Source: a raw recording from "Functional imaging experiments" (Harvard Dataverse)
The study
27 tethered Drosophila expressing GCaMP6s and tdTomato in one mushroom body output neuron type (MBON03, MBON04 or MBON22) were each imaged in five 5-min trials labelled alone, before, during, after-1h and after-2h. Housing and exposure to a second, freely moving fly differed between groups; group meanings are inferred from file labels.

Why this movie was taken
It is epoch 4 of 5 (1 h after epoch 3) from a single-housed adult female never given a second fly. Two-photon, single plane, head-fixed on an air-supported ball; neurites of MBON03 (MBON-beta'2mp). Three panels of one field: top, green, GCaMP6s (calcium); middle, GCaMP6s dF/F, black (0 or less) through purple and orange to pale yellow (1.5 or more), F0 being each pixel's 20th percentile in this movie; bottom, magenta, tdTomato (calcium-insensitive). 300 frames, 1.00 s apart, 0 to 300.6 s, each the mean of 8 raw frames; 0.311 µm/pixel; orientation unknown. No timed stimulus; walking not shown. Aligned and smoothed, edges filled by reflection; focal drift, deformation and bleaching uncorrected. The authors excluded the first minute because laser-scanning onset appeared to affect fluorescence.

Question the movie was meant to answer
Does the MBON03 calcium signal vary over five minutes in a fly kept alone, when and where, and is any change shared with tdTomato?

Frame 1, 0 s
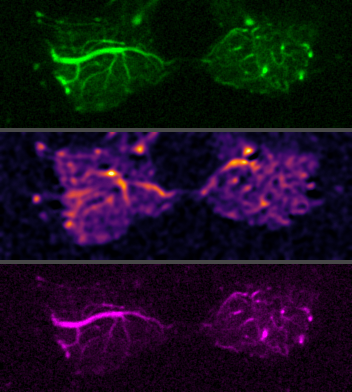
MBON03 is a mushroom body output neuron, known from other work to be glutamatergic, with about one cell per hemisphere. Its dendrites in the β'2mp compartment collect input from Kenyon cells, which carry odour and other sensory information. Local dopamine adjusts those synapses, and the output helps bias approach or avoidance. The experiment asks how this neuron's calcium fluctuates spontaneously in a fly kept alone, with no timed stimulus. Voltage-gated and synaptic calcium entry should raise GCaMP6s, while movement or focal shift should alter tdTomato too.

The neurons' arbors form two territories, probably on either side of the midline, with a faint neurite between them. On one side a thick trunk branches within the plane; on the other, the plane cuts arbors into arcs and puncta, so their different looks need not mean different activity. Dendrites and axons cannot be told apart here.

Both arbors start above their own low baseline, as dF/F is broadly raised, strongest in thin branches and a few spots. This could be real bilateral activity, but scan onset could contribute. Bright dF/F streaks beside dark gaps suggest that some neurites sit slightly displaced from their later position. tdTomato marks much of the same anatomy, but one frame cannot show whether it changes too.

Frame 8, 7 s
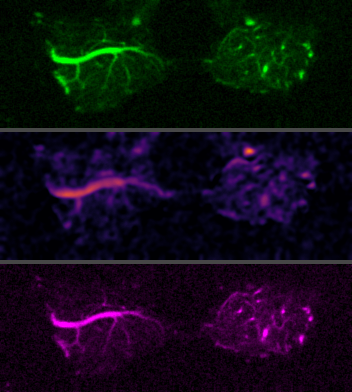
MBON03 calcium starts high in both arbors, rises for another second or two, then falls steadily. GCaMP6s in the fine branches and haze peaks at 1–2 s on both sides, while dF/F in the trunk keeps climbing until about 4 s. Bleaching alone would not produce that rise. tdTomato also sinks over these seconds, but by about 15% in the branched arbor's haze, against nearly 40% for GCaMP6s, so calcium probably accounts for most of the change. Scan onset is its likeliest trigger, because the other four trials of this fly also show a high signal within seconds of scan start that then declines; whether MBON03 is responding to the laser light cannot be told here.

The two sides change together, which would fit shared input or coupled output neurons. Within the branched arbor, the fine branches and the haze between them clear first, while the thick trunk stays raised at 7 s. Thin neurites have more membrane per volume, so their pumps probably remove calcium faster, whereas the trunk fills and empties slowly.

The tissue also shifts: in both channels some thin neurites fade or move and a small twig appears above the trunk. Local streaks, and part of the trunk's lasting signal, may therefore reflect focus.

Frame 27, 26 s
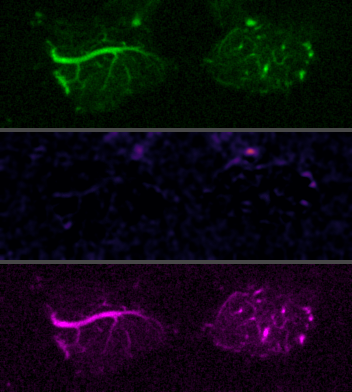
MBON03 produces a second, longer calcium transient and then returns to its low baseline. GCaMP6s dF/F nearly clears from the branched arbor by 10 s, climbs again from 13 s, is high at 16–20 s, and has mostly gone by 23–26 s. tdTomato in the arbors changes far less, so calcium entry, probably from a bout of spontaneous input or spiking, is the likeliest cause. Scan onset alone poorly explains a rebound this late, although it still falls within the excluded first minute.

At 16 s calcium fills the trunk, branches and surrounding haze; the haze then weakens while the trunk persists to 23 s, repeating the earlier order of clearance. The opposite arbor takes part too, more weakly: its haze gains about 20% in GCaMP6s while its tdTomato haze stays nearly level, although the sharpest streaks beside dark gaps still suggest slight displacement. A rise on both sides again fits shared input. A bright spot above the opposite arbor remains raised at 26 s; its weak tdTomato leaves local calcium and focus hard to separate.

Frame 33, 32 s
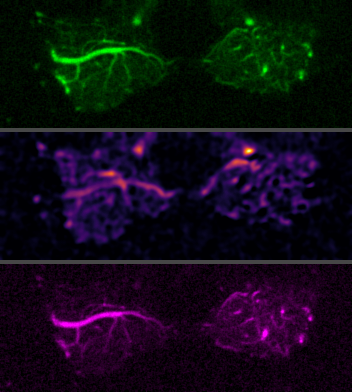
MBON03 begins a third calcium rise, this time more clearly in both arbors. At 27–28 s GCaMP6s dF/F increases mostly as narrow streaks along the trunk and its midline-directed branch, then sinks at 29 s. By 30 s calcium spreads through the fine branches and surrounding haze on both sides, stays raised at 31 s and is highest at 32 s. tdTomato does not brighten across the arbors, so this broad rise is probably real calcium entry. The diffuse increase in the opposite arbor makes its participation more convincing than before, fitting shared input or coupling, though 1-s frames cannot show which side leads.

The sharpest streaks need more caution: by 32 s tdTomato also reveals the twig above the trunk and more of the midline-directed neurite, so tissue movement has brought them into focus. The bright spots above both arbors flicker along with the early streaks, making movement a likelier contributor to their signal too.

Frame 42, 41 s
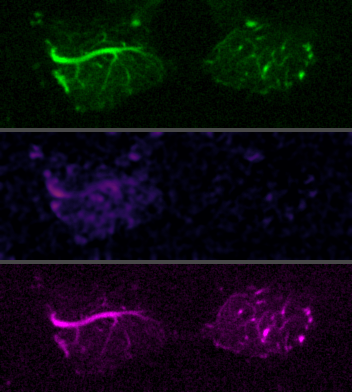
MBON03 sustains its third calcium rise in both arbors until about 36 s, then returns toward baseline, faster in the opposite arbor. GCaMP6s dF/F keeps spreading through the fine branches and haze, so the peak comes at 34–36 s, not at 32 s. It drops sharply by 38 s. tdTomato rises and falls with it, but much less than GCaMP6s, so calcium remains the main change. Several seconds at a high level suggest continued spiking or synaptic input rather than one brief burst followed by slow GCaMP6s decay.

By 41 s the opposite arbor is almost at baseline, while the branched arbor's haze, weakest at 40 s, brightens slightly again beside a raised outer trunk end. This could be renewed activity on one side, but the tissue shifts in the same second, so focus may contribute. The lingering haze also weakens my earlier idea that thin neurites always clear first.

Tissue movement sharpens the final drop: in tdTomato too, the midline-directed branch and the twig above the trunk fade by 41 s. The spot above the opposite arbor dims, rebounds at 40 s, then nearly vanishes from dF/F as it shifts, again favouring movement there.

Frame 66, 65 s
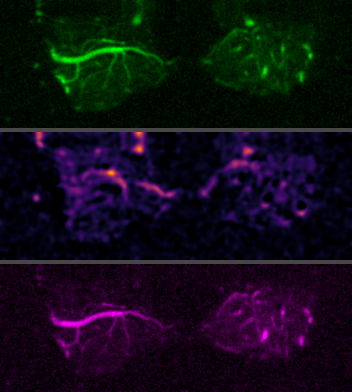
MBON03 produces one more, weaker calcium rise at 43–46 s, settles to its lowest level so far, and then begins a new rise in both arbors. The first rise spreads through the fine branches and haze of both sides while haze tdTomato hardly changes, which fits shared input. It has mostly gone by 49 s in the branched arbor, so this event is briefer than the third. A faint bilateral haze at 50–53 s is probably a small further rise, and both arbors are nearly silent at 57–61 s. Thin lines along the trunk and midline-directed branch come and go without the haze, so they probably reflect focus.

From 62 s GCaMP6s builds again, gaining about 40% in the haze of each arbor by 65 s, well beyond the tdTomato change, so calcium is entering. Tissue movement, perhaps the fly moving, is laid over it: in tdTomato too, the midline-directed branch, the twig above the trunk and the opposite arbor's upper arc sharpen at 65 s, while its puncta change shape and leave dark holes in dF/F. Those streaks exaggerate the rise, but they do not account for the diffuse signal on both sides.

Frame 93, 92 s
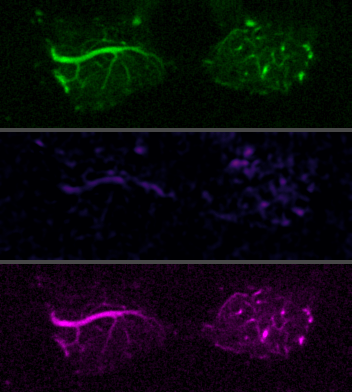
MBON03 carries its new calcium rise through two peaks in both arbors, then lets it fall, now well past scan onset. GCaMP6s climbs to a first peak at 68 s, partly drains by 70–73 s even as the twig and midline-directed branch lose their streaks, and reaches a higher second peak at 75–77 s. The haze of the two arbors rises almost equally there, about 50% above baseline in the branched arbor and a little over 40% in the opposite one, so both sides clearly take part. tdTomato rises too, but only by about a tenth in the haze, so most of this is probably real calcium entry from two bouts of spiking or synaptic input.

The signal stays raised until about 80 s and drops by 83–85 s. The haze fades before the trunk, which is still raised at 83 s and leaves only a thin line by 92 s. This again fits slower clearance in thick neurites, though focus may contribute. The twig and midline-directed branch sharpen in tdTomato at 74–78 s, so movement inflates those streaks. A faint rise in the opposite arbor's haze near 90 s, hardly visible in its partner, is too small to call a separate bout.

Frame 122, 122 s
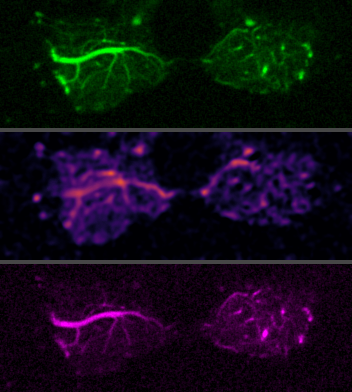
MBON03 produces only small, brief calcium flickers for almost half a minute, then raises calcium abruptly in both arbors between 121 and 122 s. Weak haze comes and goes in the branched arbor near 95 s and again at 103–108 s, and in the opposite arbor near 110 s. At 103 s much of the sharper dF/F lies in the twig, midline-directed branch and opposite upper arc, which movement explains better than calcium. A more convincing pulse fills the haze of both arbors at 116–117 s, about 25% above its starting level with much less change in tdTomato, and has mostly left the opposite arbor by 119 s.

The large rise follows a weak, low signal at 119–120 s rather than building slowly. Within about two seconds the trunk, fine branches and haze fill together, the opposite arbor somewhat less, while tdTomato in the haze hardly brightens. Such a quick start on both sides fits a sudden burst of shared input or spiking.

tdTomato also shows more of the midline-directed branch at 122 s, so focus inflates its streak. The trunk does not clearly lead the fine branches, so there is no sign that calcium starts there.

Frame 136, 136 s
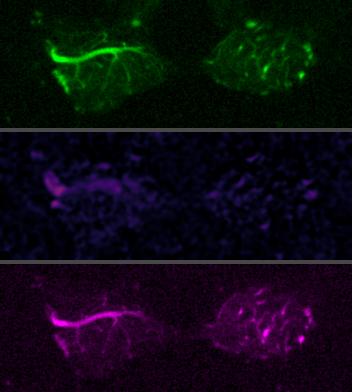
MBON03 holds its calcium high for roughly ten seconds, sagging partway through, and then returns close to baseline. GCaMP6s dF/F is strongest at 122–126 s along the trunk, twig and midline-directed branch, weakens at 127–129 s and brightens again at 130–132 s. That second brightening is only partly calcium. In the branched arbor's haze tdTomato rises at the same moment, by about a fifth, so tissue moving into focus explains much of it; the opposite arbor gains only slightly at 130–131 s and is fading by 132 s. The trunk's modest recovery while its tdTomato does not brighten leaves room for a small second burst. The sustained level itself still suggests continued synaptic input or spiking rather than slow indicator decay.

Calcium then falls quickly. At 134 s the opposite arbor is nearly clear while the branched arbor seems to keep some haze, but its tdTomato haze is raised too, so this need not mean longer activity on that side. The trunk remains filled after the haze has gone, again fitting slower clearance in a thick neurite. tdTomato loses much of the midline-directed branch by 136 s, so focus hastens that streak's disappearance. The trunk's outer end stays raised, but its altered tdTomato shape makes displacement a likely contributor.

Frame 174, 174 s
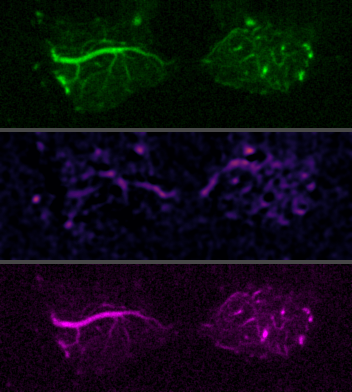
MBON03 falls silent for about ten seconds, produces one moderate calcium bout of some eight seconds, and at 174 s begins another. The last of the previous event drains from the outer trunk end after 142 s, and at 145–153 s GCaMP6s is at a low point in both arbors, so input or spiking probably paused.

Calcium returns unevenly. From 155 to 157 s the opposite arbor carries a diffuse haze while the branched arbor's haze is still dark, and tdTomato haze changes little on either side, so the opposite arbor probably leads by one to three seconds. The branched arbor then fills at 158–159 s, and both stay raised until about 166 s, with peaks near 159 and 164 s. The tdTomato trunk and haze do not brighten to match, favouring real calcium entry sustained by several seconds of input. Most of it has gone by 168 s.

At 173–174 s the bright lines along the midline-directed branch and opposite upper arc are largely movement: tdTomato reveals both more clearly, and its puncta change shape. Beneath them, though, diffuse GCaMP6s haze has already risen in the opposite arbor by 174 s, by about 20% with little change in tdTomato, so a calcium rise is starting there while the branched arbor's haze is still low.

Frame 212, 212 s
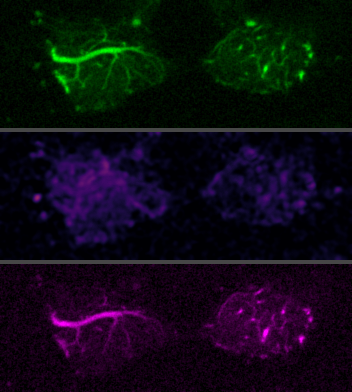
MBON03 completes the rise begun at 174 s, goes silent, then produces a larger calcium bout and starts another. At 175–178 s GCaMP6s haze fills both arbors almost equally, about 30–40% above baseline, while tdTomato haze hardly changes, so a real burst accompanied the tissue movement of 173–174 s. It fades by 180 s, and both arbors are almost empty at 187–189 s.

From 190 s the opposite arbor shows haze in dF/F while the branched arbor shows mainly streaks. By 193 s GCaMP6s fills the fine branches and haze on both sides, with the strongest signal at 194–195 s and more of it in the branched arbor. At 199 s the haze has weakened while the trunk stands out, and by 206 s both arbors are at baseline. tdTomato shows no change of similar size, so repeated bouts of spontaneous input or spiking are likely.

A diffuse signal returns to the opposite arbor at 209–210 s and to the branched arbor by 211–212 s, suggesting that one side can lead by about a second, though movement at 209 s blurs this. At 212 s the haze is full while the trunk hardly stands out. Thin neurites, with more membrane per volume, probably gain and lose calcium faster, with the trunk lagging. The twig and lower branches are also clearer in tdTomato, so focus probably adds to their streaks, but not to the broad haze.

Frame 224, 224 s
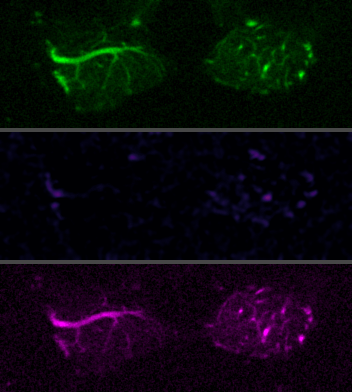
MBON03 holds the calcium rise seen at 212 s for about eight more seconds, then shuts it down abruptly in both arbors. The fine branches and haze stay raised through 220 s, too long for one brief burst to explain easily, so synaptic input or spiking probably continued. The trunk, barely visible in GCaMP6s dF/F at 212 s, fills gradually to a high level at 217–220 s without matching tdTomato brightening. This supports the idea that thick neurites lag behind thin ones.

The opposite arbor drops first, at 221 s; by 222 s most calcium has gone from both arbors, and the branched arbor is nearly silent at 224 s. The trunk empties about a second after the haze and is still faintly raised at 223 s although its tdTomato is dimming, so it lags on the way down as well as on the way up. Input probably stopped suddenly, leaving clearance and GCaMP6s decay to set the fall.

The outer trunk end and the neurite below it stay raised, but their tdTomato outlines shift slightly, so displacement probably contributes. The same caution applies to the opposite arbor's remaining puncta.

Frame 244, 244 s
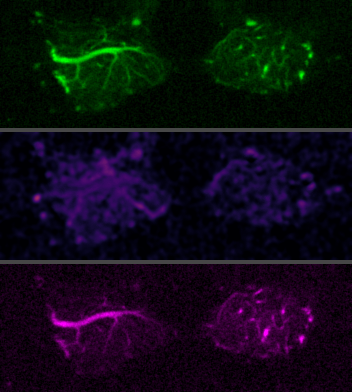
MBON03 stays close to baseline for about 17 s apart from one faint event, then raises calcium rapidly in both arbors. At 228–231 s a weak GCaMP6s haze appears on both sides, first with streaks and movement in the opposite arbor, and lingers in the branched arbor until about 239 s, while the opposite arbor shows mainly scattered puncta. This may be low-level shared input that continues longer on one side, but it is close to the limit of what can be judged. The thin trunk line at 227 s appears as the trunk briefly brightens in tdTomato too, so displacement is likelier there.

Both arbors are almost silent at 241–242 s, yet by 244 s calcium fills the fine branches, haze and trunk, more strongly in the branched arbor. tdTomato rises far less, so renewed spiking or synaptic input is likely, arriving on both sides within about 2 s. This start is as abrupt as the one at 122 s, again suggesting a sudden burst of shared drive. The opposite upper arc sharpens in tdTomato too, so focus inflates its streak; the bright midline-side branch is too faint in tdTomato to judge.

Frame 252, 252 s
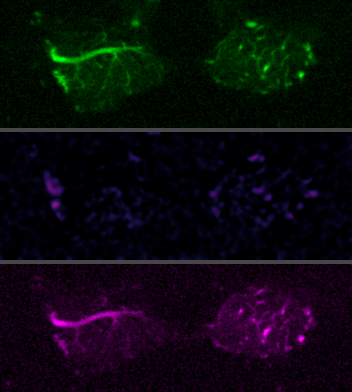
MBON03 peaks about a second after the previous frame, then lets its calcium fall in both arbors until it is near baseline by 252 s. GCaMP6s dF/F is highest at 245 s, drops in the opposite arbor by 247 s and fades on both sides over the next few seconds. tdTomato also declines, but much less in the haze. With no plateau like the one at 212–220 s, this fits a brief burst of input or spiking followed by calcium clearance and indicator decay.

The trunk stands out at 247 s as the opposite haze weakens, but at 249–251 s weak haze seems to outlast most of it. That reversal is probably not a difference in clearance, because the trunk's tdTomato dims strongly over the same seconds, by roughly a fifth from 247 to 251 s, as it slips out of focus. Allowing for that, the trunk again empties no sooner than the haze. The thin line beside a dark gap at 251 s points to the same displacement.

The outer trunk end and the neurite below it stay raised, as they did at 224 s, and the outer end brightens in tdTomato too. The tissue has therefore shifted, perhaps because fly movement accompanies some of these events. The opposite arbor's lingering puncta need the same caution.

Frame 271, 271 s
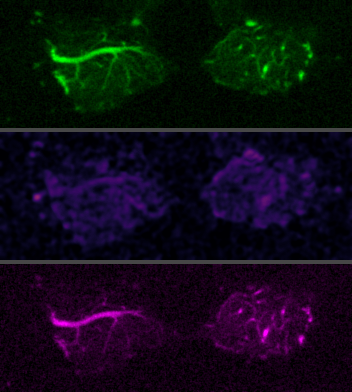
MBON03 produces one brief calcium pulse, falls silent, then starts another rise that the two arbors share about equally. At 254–256 s GCaMP6s dF/F fills the fine branches and haze on both sides, strongest around the trunk, and is almost gone by 258 s. With no matching rise in tdTomato haze, this suggests a short burst of input or spiking. By 261 s the branched arbor is essentially silent.

Weak haze then returns to the opposite arbor at 265 s while the branched arbor stays near baseline; both are raised at 268 s and more fully at 270–271 s. The opposite side may lead here, as it seemed to at 155–157 s, but this time the case is weaker: the branched arbor's tdTomato haze dips by about a tenth at 264–267 s, which could hide the start of its own rise. Shared input probably drives most of the event either way.

Movement adds to the 268–271 s signal: the midline-directed branch and lower branches also sharpen in tdTomato, though haze tdTomato does not brighten to match. The outer trunk end stays raised at 258 s in an otherwise quiet arbor, again favouring displacement there.

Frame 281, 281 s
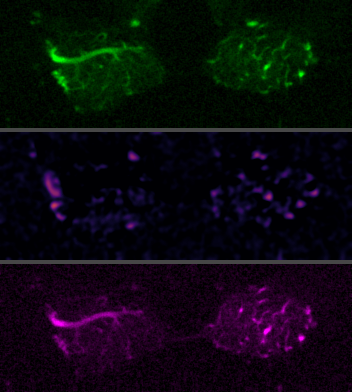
MBON03 carries the rise seen at 271 s to an unequal peak, then drops close to baseline by 281 s. In the branched arbor, GCaMP6s dF/F keeps building through the haze, fine branches and trunk to its highest level at 274–276 s. The opposite arbor, as raised as its partner at 270–271 s, settles slightly by 273 s and then holds steady. tdTomato does not build up with the branched arbor; in the trunk it dims, so the real calcium gain there may be larger than dF/F suggests. Input or spiking probably intensified on one side while staying level on the other, which fits shared drive with a side-specific addition.

Most calcium is lost between 276 and 278 s on both sides, and haze lingers in the lower branched arbor until about 279–280 s. Movement exaggerates this fall: the trunk's middle and fine branches dim in tdTomato too, the opposite upper arc fades, and the neurite between the arbors appears. The sudden emptying of the trunk is therefore mostly loss of focus. The outer trunk end stays raised and broadens in tdTomato, again favouring displacement over trapped calcium; the remaining puncta need the same caution.

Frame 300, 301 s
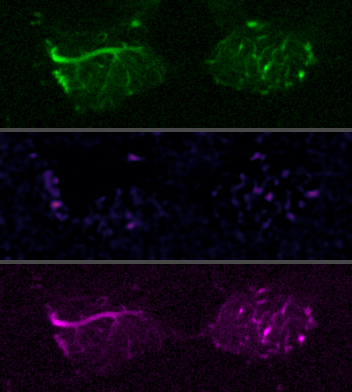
MBON03 stays quiet through 292 s, then produces one last brief calcium rise in both arbors. The dF/F is almost black at 286–292 s, but the trunk's tdTomato is also dimmer than at any earlier time, so loss of focus deepens the darkness and this need not be the neuron's quietest moment. GCaMP6s returns from 293 s, seen first in the opposite arbor, fills the fine branches and haze on both sides by 294–295 s, and has mostly gone by 298 s. tdTomato brightens a little as the tissue moves back, but much less than GCaMP6s, so focus alone poorly explains the rise. A short burst of shared input or spiking is likelier, with the two arbors nearly equal. It looks modest in dF/F because bleaching and drift have lowered the signal; measured against tdTomato it is about as large as several earlier rises.

The outer trunk end fades by 292 s, does not stand out during the 295 s rise, then returns at 298–301 s in quiet arbors. This strengthens the case for displacement over trapped calcium.

Over five minutes alone, MBON03 calcium thus varies in repeated, mostly bilateral bouts that tdTomato shares only weakly, while many sharp streaks and spots follow movement.

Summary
MBON03 is known to pool Kenyon cell input in β'2mp through dopamine-adjustable synapses and to help bias approach or avoidance. With no timed stimulus, its calcium, reported by GCaMP6s, rose in repeated bouts separated by near silence. Early rises came at 0–4, 13–20 and 30–36 s, with weaker ones near 45 and 51 s, all within the excluded minute. Later bouts came at about 62–80 s (peaks at 68 and 75 s), 116 s (small), 122–132 s, 158–166 s, 174–178 s, 190–199 s, 211–221 s, 243–248 s, 254–256 s, 265–277 s and 294–296 s. Some were brief pulses. Others lasted many seconds, probably through continued synaptic input or spiking. Calcium usually filled fine branches, surrounding haze and trunk in both arbors, often somewhat more in the branched one, then fell as clearance and indicator decay took over. Both arbors were nearly silent around 57–61, 145–153, 187–189, 206–208, 241 and 286–292 s. Tissue movement added streaks and puncta throughout.

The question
The movie answers mostly yes. MBON03 calcium clearly varies after the first minute: both arbors are silent at 150 s, filled at 164 and 175 s and quiet again at 188 s. The rises at 75, 122–126, 194 and 212–220 s show this best. The broad changes are bilateral and closely correlated between sides. tdTomato is not perfectly flat: arbor-wide it follows GCaMP6s at roughly a fifth of the size, through focus, light leaking between channels, or both. The bouts remain when GCaMP6s is divided by tdTomato, so they are probably real calcium signals. Streaks along the midline-directed branch, twig and opposite upper arc are shared more strongly with tdTomato and are partly movement, even at 65 and 174 s, when a real rise lies beneath them. The high signal at 0 s is probably tied to scan onset, since all five trials of this fly show an early high, declining signal. Bleaching and drift lower the late dF/F: against tdTomato the late rises are as large as earlier ones. One fly and one epoch cannot show an effect of housing or being alone.

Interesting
First, the arbors rise together but not identically. The opposite arbor seemed to lead by one to three seconds at 155–157 and 209–210 s, and the branched one kept building alone at 271–276 s. Each MBON03 is known to send its dendrites across the midline to the other hemisphere's β'2mp [PMC4273437], and MBON11 synapses onto those dendrites [PMC7909955], so shared drive with side-specific input or inhibition could explain this. I am confident of the co-activation, but unsure of the leads because the plane cuts each arbor differently. Fast volumetric imaging, with one side silenced, would test it.

Second, tissue shifts accompany several rises (62–65, 122, 174 and 244 s). In other flies, glutamatergic neurons as a group become more active during walking [PMC10168698], so walking or arousal might drive MBON03, or movement may simply coincide with its activity. My confidence is low because walking is not shown. Ball tracking aligned to motion-corrected GCaMP6s/tdTomato ratios, plus recordings of β'2-innervating dopamine neurons, would help.

Third, the trunk tended to lag the fine branches by about a second and to empty later, as at 199 and 223 s; the apparent exceptions at 249–251 and 278 s came as the trunk dimmed in tdTomato. Spread from thin neurites or slower clearance in thick ones could explain the lag. My confidence is moderate, because the trunk is partly saturated and drifts in focus. Faster three-dimensional calcium imaging paired with voltage imaging could separate calcium spread from spiking and focus.

